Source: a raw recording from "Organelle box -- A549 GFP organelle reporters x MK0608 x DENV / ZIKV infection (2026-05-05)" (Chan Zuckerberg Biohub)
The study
Live A549 human lung adenocarcinoma cells carrying one GFP organelle marker and one mCherry virus reporter are filmed with or without DENV or ZIKV, in MK-0608 (an inhibitor of viral genome replication) or its solvent DMSO.

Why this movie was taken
It is one of 16 fields of the uninfected, DMSO-treated well, a control in a systematic collection; nobody chose it for what it shows. Fields of a well may overlap. Top left: GFP-G3BP1, a stress granule marker (maximum projection, perhaps not the cells' whole depth). Top right: label-free phase, one plane. Bottom left: mCherry pAL40, a DENV infection sensor; from general knowledge, such sensors are anchored in the endoplasmic reticulum and move into the nucleus once cut by viral protease. Bottom right: merge, GFP green, mCherry magenta. Spinning-disk confocal, 0.353 µm per pixel, gamma 0.7, fixed contrast; the brightest parts can saturate. Only 4 frames, at 0, 6, 12 and 18 h after the first, so cells can move, divide or detach unseen. Bleaching, drift and focus are uncorrected.

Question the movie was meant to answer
Without virus or antiviral, how do the cells, the G3BP1 signal and the sensor signal look, and do they change over 18 h?

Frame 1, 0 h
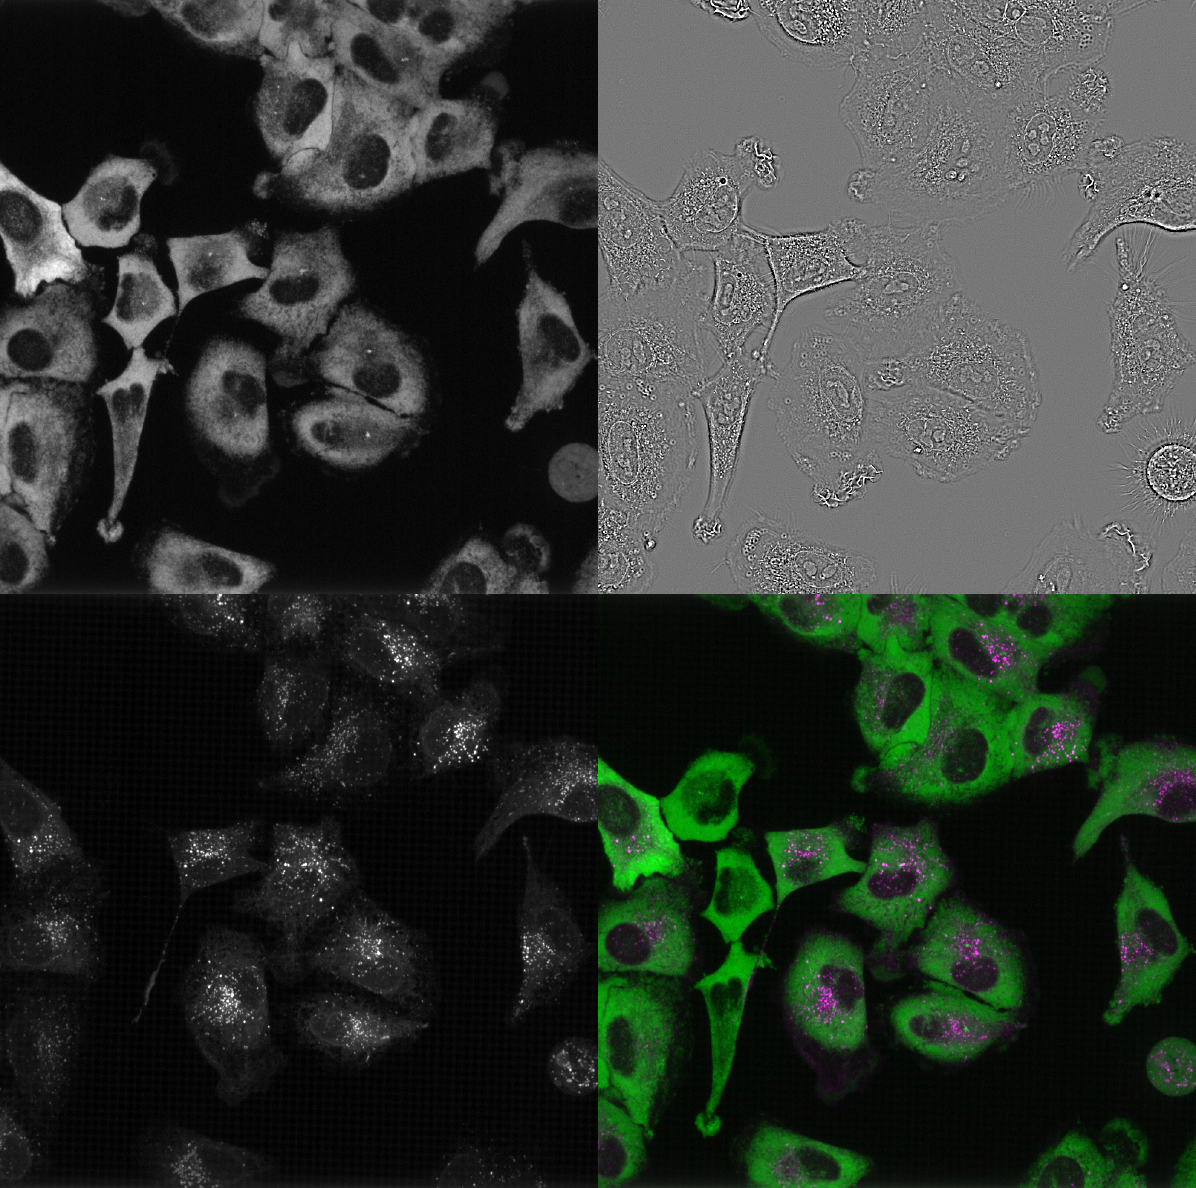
These A549 cells are in an unstressed, uninfected state and give the baseline for two reporters. G3BP1 is a cytosolic RNA-binding protein. When stress stalls translation, it condenses with mRNA released from ribosomes into stress granules [PMC10824102], a response dengue and Zika viruses suppress in other human cells [PMC5225315]. The DENV sensor should stay tethered to the ER until viral protease cuts it and frees mCherry to enter the nucleus, as in a related reporter [PMC9640912]. This well asks what both do over 18 h with neither virus nor drug.

GFP-G3BP1 now fills the cytoplasm smoothly and leaves nuclei dark, at levels that differ between cells. Several cells, roughly a third, hold one or a few tiny bright spots near or over the nucleus, not the many granules of a stress response; their identity is open. Some nuclear shadows look notched, though phase shows smoother outlines for several of them, so overlying cytoplasm probably contributes. The sensor forms a faint haze plus bright puncta clustered beside the nucleus. Over nuclei the haze is usually somewhat weaker than in nearby cytoplasm, and some nuclei have a faint rim, which suits ER and nuclear envelope, so there is no sign of cleavage. The puncta are probably lysosomes, where mCherry stays fluorescent [PMC3931630], rather than ER. Several G3BP1-positive cells show almost no sensor, so expression is mosaic.

The sparse cells, covering about half the field, look motile, with ruffled margins and drawn-out tails. One rounded cell, ringed by retraction fibres, has G3BP1 throughout with no dark nucleus, as expected in mitosis once the nuclear envelope has broken down.

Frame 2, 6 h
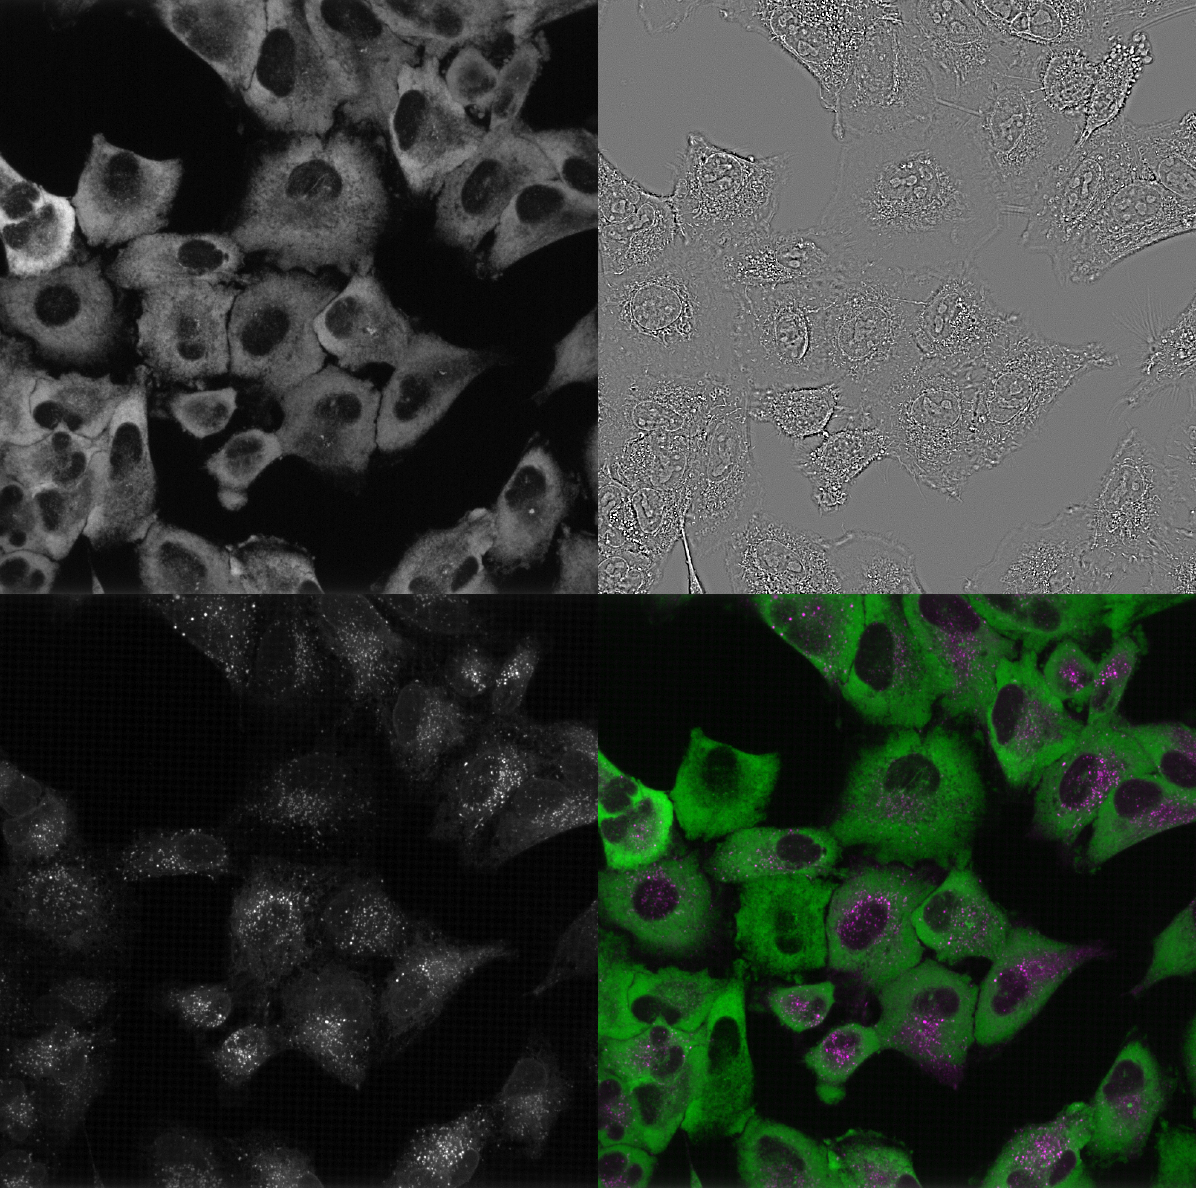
The A549 cells keep growing and moving without mounting a stress response. Loosely scattered cells have spread and joined into patches with closely apposed borders, raising their cover of the field from about half to two thirds, and fewer drawn-out tails remain. More cells now occupy the field. Two pairs of small, compact neighbours, each cell carrying sensor puncta, are probably recent daughters still flattening out; one of them is blebbing, which could follow division or mark damage. An unusually G3BP1-rich cell at the field edge showed one nucleus at 0 h; two nuclei now lie in that G3BP1-rich area, with a bright band between them, so it may have divided, though the edge cuts it off. No division was caught and cells could also have migrated in. In one crowded patch several nuclei look split or two-lobed in G3BP1. The earlier rounded cell is no longer identifiable, so its outcome is unknown.

G3BP1 remains smooth in the cytoplasm and excluded from nuclei, with one or a few bright specks in a number of cells, so no broad stress-granule assembly is evident. The sensor also still reads uncleaved: its haze over most nuclei about matches the surrounding cytoplasm, and faint nuclear rims suit an ER-anchored pool. The bright puncta are fewer for the area of cells, by roughly a third, while the typical haze is unchanged. That argues against simple bleaching of all sensor, but spreading, focus or cell turnover could explain it. Sensor-poor cells persist.

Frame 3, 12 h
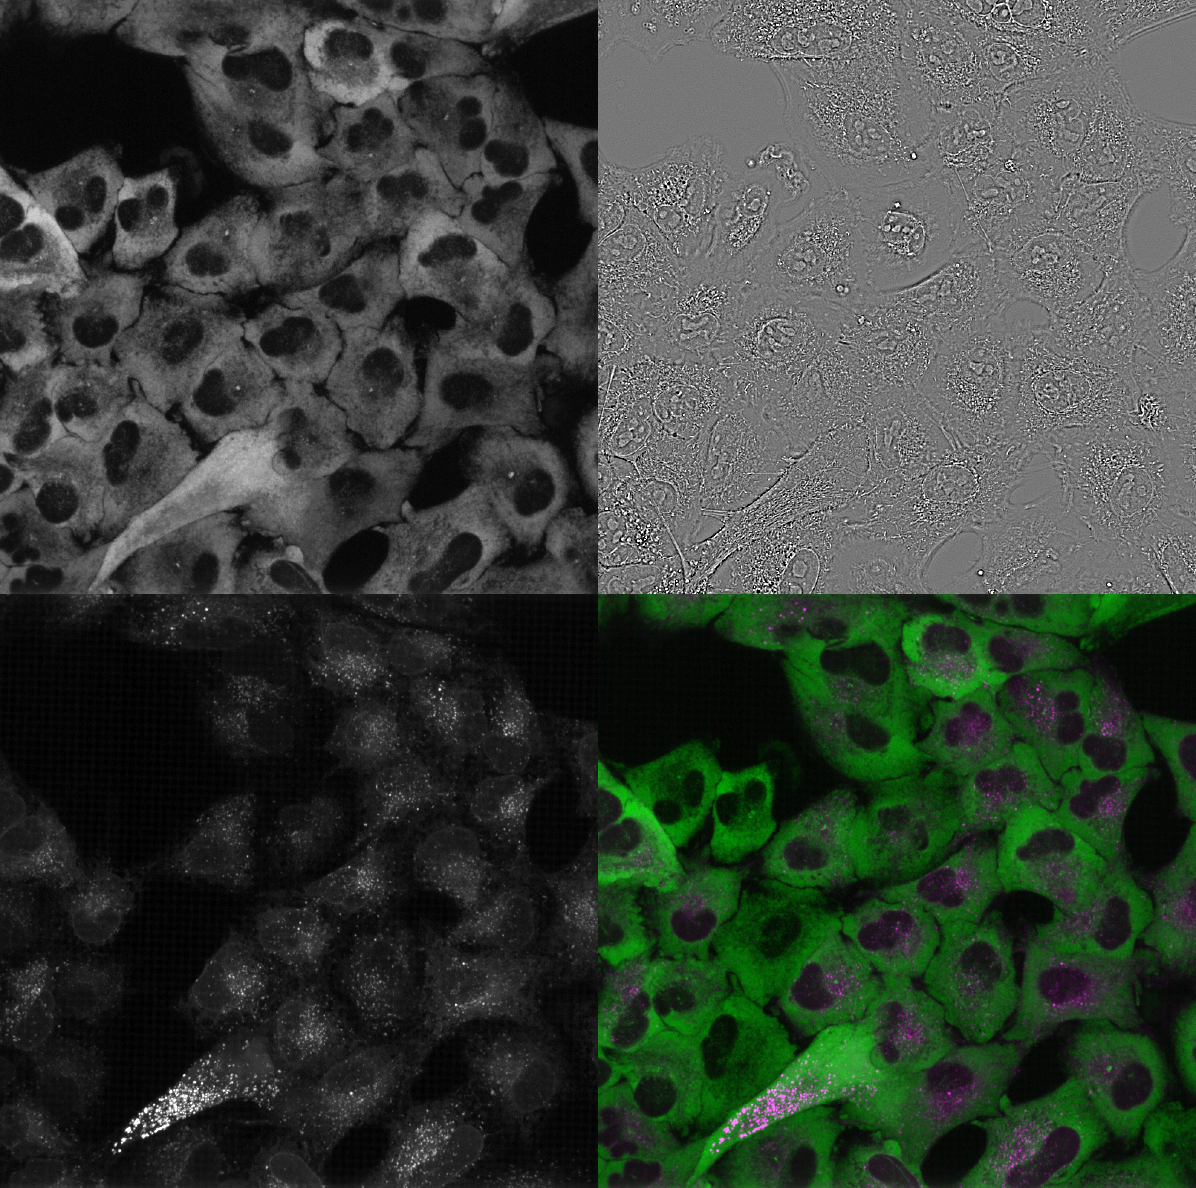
The A549 population has expanded into a nearly continuous sheet, still with no stress response. Cells now cover about 85% of the field and meet along close borders, leaving only a few gaps. Division probably contributes: beside the G3BP1-rich cells at the field edge, where one sensor-free cell sat at 0 and 6 h, two sensor-free neighbours now lie, as sisters would. No mitosis was caught, and immigration is possible. More nuclei look indented or two-lobed in G3BP1. Some are truly constricted or paired, because the sensor's nuclear rim or the phase outline shows it too; others have a rounder rim, so overlying cytoplasm makes part of the notch. Recent division, crowding or binucleate cells could account for the real ones.

G3BP1 stays smooth and cytoplasmic, with one or a few specks beside the nucleus in many cells. The sensor shows faint rims, perinuclear puncta and a weak haze over nuclei. In most cells that haze about matches the cytoplasm, and the minority of nuclei that look brighter than their surroundings are still faint, so there is no clear sign of protease activity.

One elongated cell now stands out, rich in both reporters, its puncta packed into a narrow tail. Those puncta carry sensor rather than concentrated G3BP1, so they are probably lysosomes or aggregates from high expression, not stress granules. A smooth, puncta-free sensor patch near its broad end lies where G3BP1 is brightest, so it is more likely cytoplasm or ER than a sensor-filled nucleus. Its nucleus cannot be placed with confidence, so cleavage cannot be judged there. The cell may have migrated in.

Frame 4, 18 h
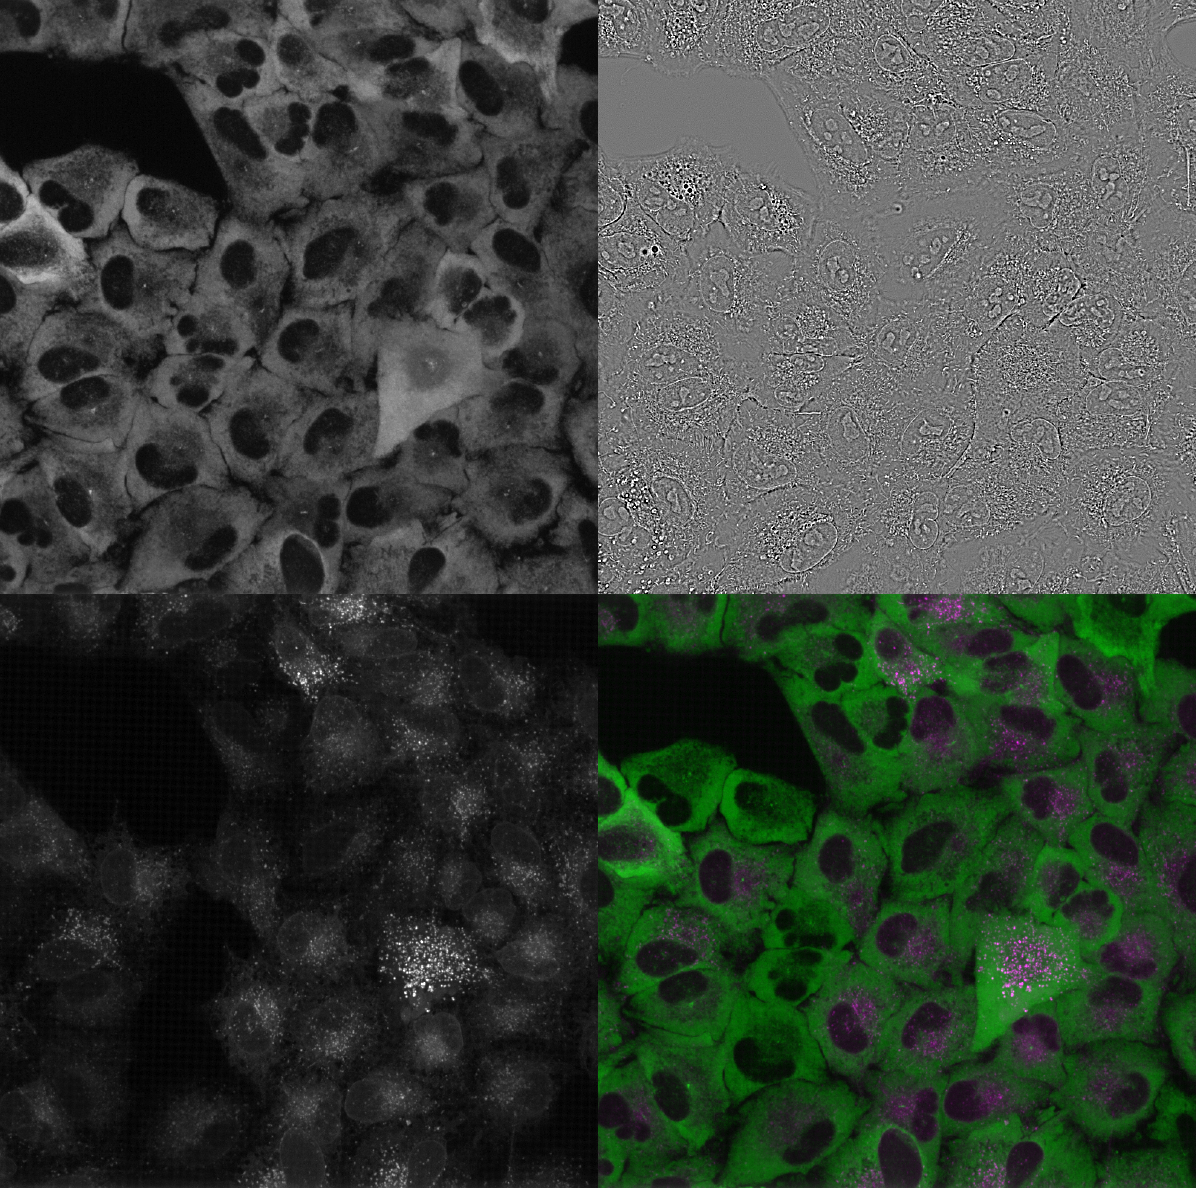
The A549 cells have packed into an almost continuous sheet over about 94% of the field, leaving one large gap, and still show no stress response or clear sensor cleavage. Several compact neighbours press together in pairs. The members of two such pairs match in sensor level: one pair is almost sensor-free, the other faintly hazy. That would suit sisters inheriting their mother's expression, as would the two sensor-free neighbours beside the gap, but no mitosis was caught. Their nuclei look notched or multi-lobed in G3BP1. In the hazy pair, phase and the sensor's nuclear rims give smoother, nearly oval outlines, so cytoplasm overlying the nuclei makes part of the notching. In at least one cell of the sensor-free pair, phase shows separate outlines, so it may be binucleate, perhaps from faulty division.

A cell rich in both reporters, probably the tailed one from 12 h, now lies some 65 to 95 µm farther along, opposite to where that tail pointed. It has spread into a polygon, its sensor puncta scattered over and around the nucleus, as if the tail was a trailing rear since retracted. Its nucleus is only partly dark for G3BP1, probably because of overlying cytoplasm.

G3BP1 remains smooth apart from one or a few small specks beside or over the nucleus in many cells. Nuclei carry only the same faint sensor haze as before, and none clearly fills with sensor, though dense puncta hide the nucleus of the reporter-rich cell. Over 18 h, then, density and cell shape changed far more than either reporter's location.

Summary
G3BP1 is a cytosolic RNA-binding protein that gathers into stress granules when stress stalls translation. The ER-anchored sensor should release mCherry into the nucleus only when viral protease cuts it. Neither response was visible in these uninfected A549 cells, while the population itself changed greatly.

At 0 h, scattered cells had ruffled margins and drawn-out tails, and one rounded cell was probably in mitosis. By 6 h, cells had spread into patches. By 12 h they formed a nearly continuous sheet, and by 18 h one large gap remained. Cover rose from about 50% to 65, 86 and 94%. Division probably contributed: one sensor-free cell was replaced by two between 6 and 12 h, and a G3BP1-rich cell at the edge may have divided before 6 h. No mitosis after 0 h was caught, and immigration could add cells.

G3BP1 stayed smooth, cytoplasmic and largely outside nuclei, apart from one or a few specks in many cells. The sensor gave haze, faint nuclear rims and perinuclear puncta, the puncta probably lysosomal. Its haze over nuclei was usually about as strong as in nearby cytoplasm, or weaker. A cell rich in both reporters was elongated at 12 h; probably the same cell was polygonal at 18 h.

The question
The movie answers the question partly. All four frames show mostly healthy-looking, spreading cells with diffuse G3BP1 and no broad stress-granule assembly, and no nucleus clearly filled with sensor. A faint haze and rim over nuclei belong to this baseline, also appear in other uninfected fields, and should not be read as cleavage. Bright sensor puncta per cell area fell by about two thirds over 18 h, while the typical haze did not fall, so bleaching of all sensor is an unlikely sole cause. Spreading, focus or cell turnover could explain it; one other field of this well changed similarly and another did not, so a general loss is not shown. Mean G3BP1 signal over cells fell by about a quarter, which spreading or bleaching could explain.

Brief stress granules could form and dissolve within a six-hour interval. The nucleus of the reporter-rich cell cannot be placed at 12 h and is blurred at 18 h. Fields of one well cannot establish the range of normal behaviour, or separate an effect of DMSO.

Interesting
1. Many nuclei look notched, multi-lobed or split in G3BP1 from 6 h, and some already at 0 h. Phase and the sensor's nuclear rims show that some are truly constricted or paired, while others are nearly oval beneath overlying cytoplasm. I am confident only that both kinds exist; how much true lobing increases is not settled. Crowding, recent division, faulty mitosis or light damage could cause it. A DNA dye, a lamin marker and imaging every few minutes, with an unilluminated control, would help.

2. Sensor level varies strongly, and neighbouring pairs at 12 and 18 h match each other. Sisters may inherit expression or silencing of the reporter. Mosaicism is clear; inheritance is a guess, strengthened by one sensor-free cell giving way to two. Lineage tracking and sorting low cells for regrowth would test it. Sensor-poor cells could also hide infection in treated wells.

3. Many cells carry one or a few G3BP1 specks near or over the nucleus without visible stress, at every time and in another field. Nearly all lack a matching sensor punctum. They could be small condensates, GFP aggregates or material near the centrosome. I am sure they exist, unsure what they are. Staining for poly(A) RNA, endogenous G3BP1 and pericentrin, plus cycloheximide, which blocks stress granules in other cells [PMC10824102], would distinguish these.

